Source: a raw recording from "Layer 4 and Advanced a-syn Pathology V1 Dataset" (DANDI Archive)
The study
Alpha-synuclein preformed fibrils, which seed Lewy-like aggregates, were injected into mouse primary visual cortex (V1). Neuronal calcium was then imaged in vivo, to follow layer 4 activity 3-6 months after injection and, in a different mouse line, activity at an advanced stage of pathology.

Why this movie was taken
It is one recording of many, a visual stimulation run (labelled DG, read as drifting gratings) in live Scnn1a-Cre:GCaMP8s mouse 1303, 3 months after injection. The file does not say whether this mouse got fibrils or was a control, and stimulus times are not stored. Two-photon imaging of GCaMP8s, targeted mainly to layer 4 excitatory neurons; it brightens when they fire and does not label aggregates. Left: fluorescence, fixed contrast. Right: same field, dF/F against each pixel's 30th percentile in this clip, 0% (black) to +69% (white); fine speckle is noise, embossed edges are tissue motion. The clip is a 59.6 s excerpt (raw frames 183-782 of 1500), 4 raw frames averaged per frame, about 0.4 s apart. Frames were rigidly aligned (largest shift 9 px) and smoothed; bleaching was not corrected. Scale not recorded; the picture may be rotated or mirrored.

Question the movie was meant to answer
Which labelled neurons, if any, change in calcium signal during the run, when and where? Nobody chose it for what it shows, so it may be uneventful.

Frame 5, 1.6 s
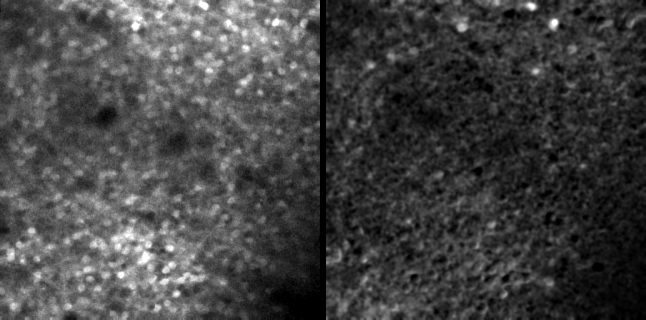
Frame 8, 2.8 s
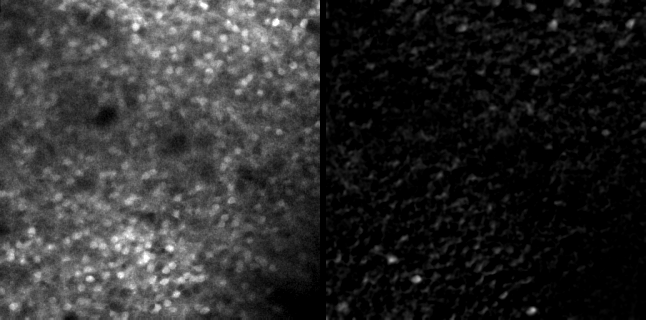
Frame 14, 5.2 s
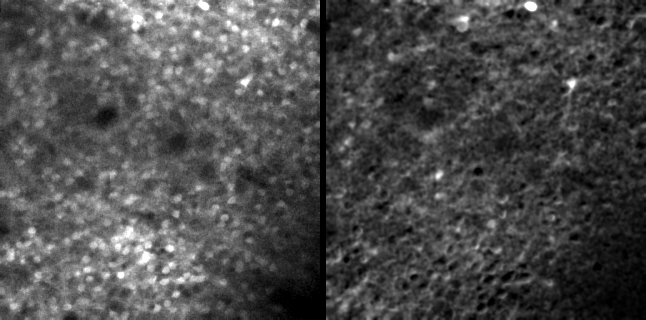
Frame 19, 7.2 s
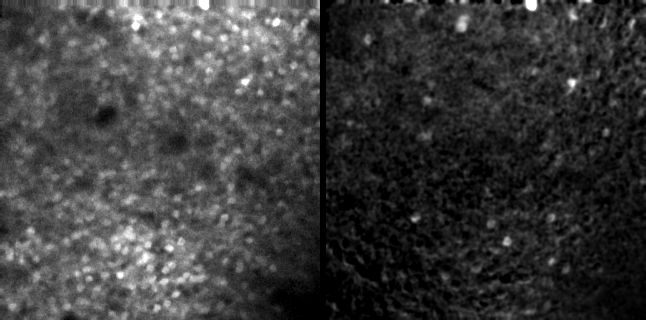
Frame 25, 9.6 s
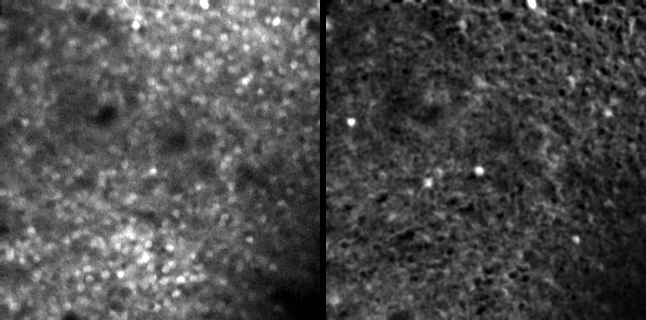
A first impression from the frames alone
A strongly active neuron becomes a dark pit during some diffuse waves, a candidate suppressed cell. Seen: the position that is bright at 9.6-11.6, 20.4-25.2 and 46.4-52.4 s is a round dark spot at 1.6, 4.8, 5.2, 16.8, 57.6 and 59.6 s, while the tissue around it brightens. At 16.8 and 57.6 s somata are sharp and this is almost the only pit nearby, so displacement is a weak explanation there. Inference: the cell may be inhibited below its usual rate on some cycles and driven on others, as opponent or surround-suppressed neurons are. An alternative is a high 30th-percentile baseline set by its frequent activity, which would make ordinary rest look dark.

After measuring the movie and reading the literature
Dark neuron pits come from the baseline choice
One very active visual-cortex neuron looks dark while the tissue around it brightens, but in all six of the dark frames checked its raw brightness stays within or above its range in quiet gaps, so the spot mainly reflects the display baseline and gives no evidence that the cell was switched off.

What could not be tested comes first: stimulus times and treatment are not stored, so grating tuning, the proposed opponent or surround mechanism, and any fibril effect are untested. One needed test, whether baseline inflation predicts pits across cells, came out negative in this movie (rho 0.12 and 0.03).

The observation stands. A strongly active neuron is bright in several frames and a pit in 6 of 6 frames cited, while its ring reads 5-18%.

The suppression reading does not stand for this cell. On linearised, locally registered fluorescence, 6 of 6 pits exceed their nearest silent gap and 0 of 6 fall below the lowest quiet frame; frame 13 alone is level with the all-gap mean and below the later gaps. An automated rule gives 13 of 14 pit frames above quiet. The reader's own refutation criterion is therefore essentially met.

The neuron is active in long episodes at about 8-14, 18-27, 36-43 and 46-55 s. Its 30th percentile is thus activity, not rest, and its silence reads -15%. When the neighbourhood rises without it, it is clipped to black. With a 5th-percentile baseline all six pits become positive. By one fixed rule, pit cells fall from 49 of 360 to 1 of 360 across six movies, while an implanted 15% drop is recovered in every cell; that implant is idealised.

Several measurements limit this. Even at the 2nd percentile the soma lags its surround in frames 5, 13, 14 and 150, so part of the contrast is true non-participation; it matches in 43 and 145. Neuropil subtraction at full weight puts 4 of 6 pits below the nearest gap, and at 0.7 puts 2 of 6 slightly below, though never below the quiet range. Frame 150 moved about 1 px, all pit frames are below median sharpness, and axial motion was not measured. Across movies, 9 of 299 pit-showing cells had a median pit level under 0.95 of quiet and were not pursued; I make no claim about them.

Processing could produce the pit, and largely did: the baseline is a per-pixel percentile of a 59.6 s excerpt in which this cell happens to be busy, with negatives clipped to black. Four-frame averaging and smoothing blur but cannot create it. Rest elsewhere in the 1500-frame raw file was not available.

The nearest opened paper, PMC5519560, reports V1 somata responding less than neuropil, which is the ordinary part. Seen: a resting cell among brightening tissue. Inferred: it lacked drive. Inhibition of a silent cell is invisible to GCaMP and remains possible but unshown. Nothing new is left.

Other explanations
1. Inhibition below the usual rate, opponent or surround-suppressed (about 4%). FOR: the cell does not rise while surroundings do in 6 of 6 frames, and full-weight neuropil subtraction puts 4 of 6 below the nearest gap. AGAINST: no pit is below the quiet range at any weight; frame 13, the deepest, is z -1.26 at full weight. Inhibition of an already silent cell would not be seen. The direction-sorting test cannot be run because stimulus times are absent. 2. Displacement or focus as main cause (about 4%). FOR: frame 150 moved about 1 px, 5, 13 and 14 up to 0.6 px, all six pit frames are below median sharpness (18th-48th percentile), and a bright neighbour touches the soma. AGAINST: frames 43 and 145 moved 0.1 px and pits persist after local registration; axial motion was not measured. 3. Bleaching: unlikely, quiet soma is lower early (420) than late (486), the opposite direction.

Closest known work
Nearest opened: PMC5519560 (passages read), mouse V1 with gratings, where cell dF/F is generally weaker than neuropil dF/F. Same: somata lagging responding neuropil. Different: layer 2/3, OGB and GCaMP6s, and no percentile-baseline pits in the passages read. PMC8643497 (passages read): seeded alpha-synuclein cortex; corrects neuropil and takes F0 from low values, unlike this display; no suppressed cells in the passages read. PMC5823956, FISSA (abstract only): neuropil contamination. PMC7092962 (abstract only): responsiveness and selectivity by depth to layer 4. That percentile baselines are biased upward in very active cells is general knowledge; no paper was opened for it. Nothing is left as new.

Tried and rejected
First registration script failed, then replaced. Inflation against pit count: rho 0.12 and 0.03 here; other movies 0.09 to 0.25 (significant in 3 of 5) and -0.21 to 0.25 (only the 5-month run borderline, p 0.049). So the across-cell form of the explanation is weakly supported at best. Cells whose median raw pit level was below quiet: 35 of 299 over six movies, 9 of 299 below 0.95 (2 of 57 here). These 9 were not followed up and could be motion or real. An early criterion with unequal thresholds (22 of 150 to 3 of 150) is superseded by a check. No clear fixed period in the main field mean. The other 3-month run did not match this field by translation (0.08); the 5-month run did (0.59; local 0.88).

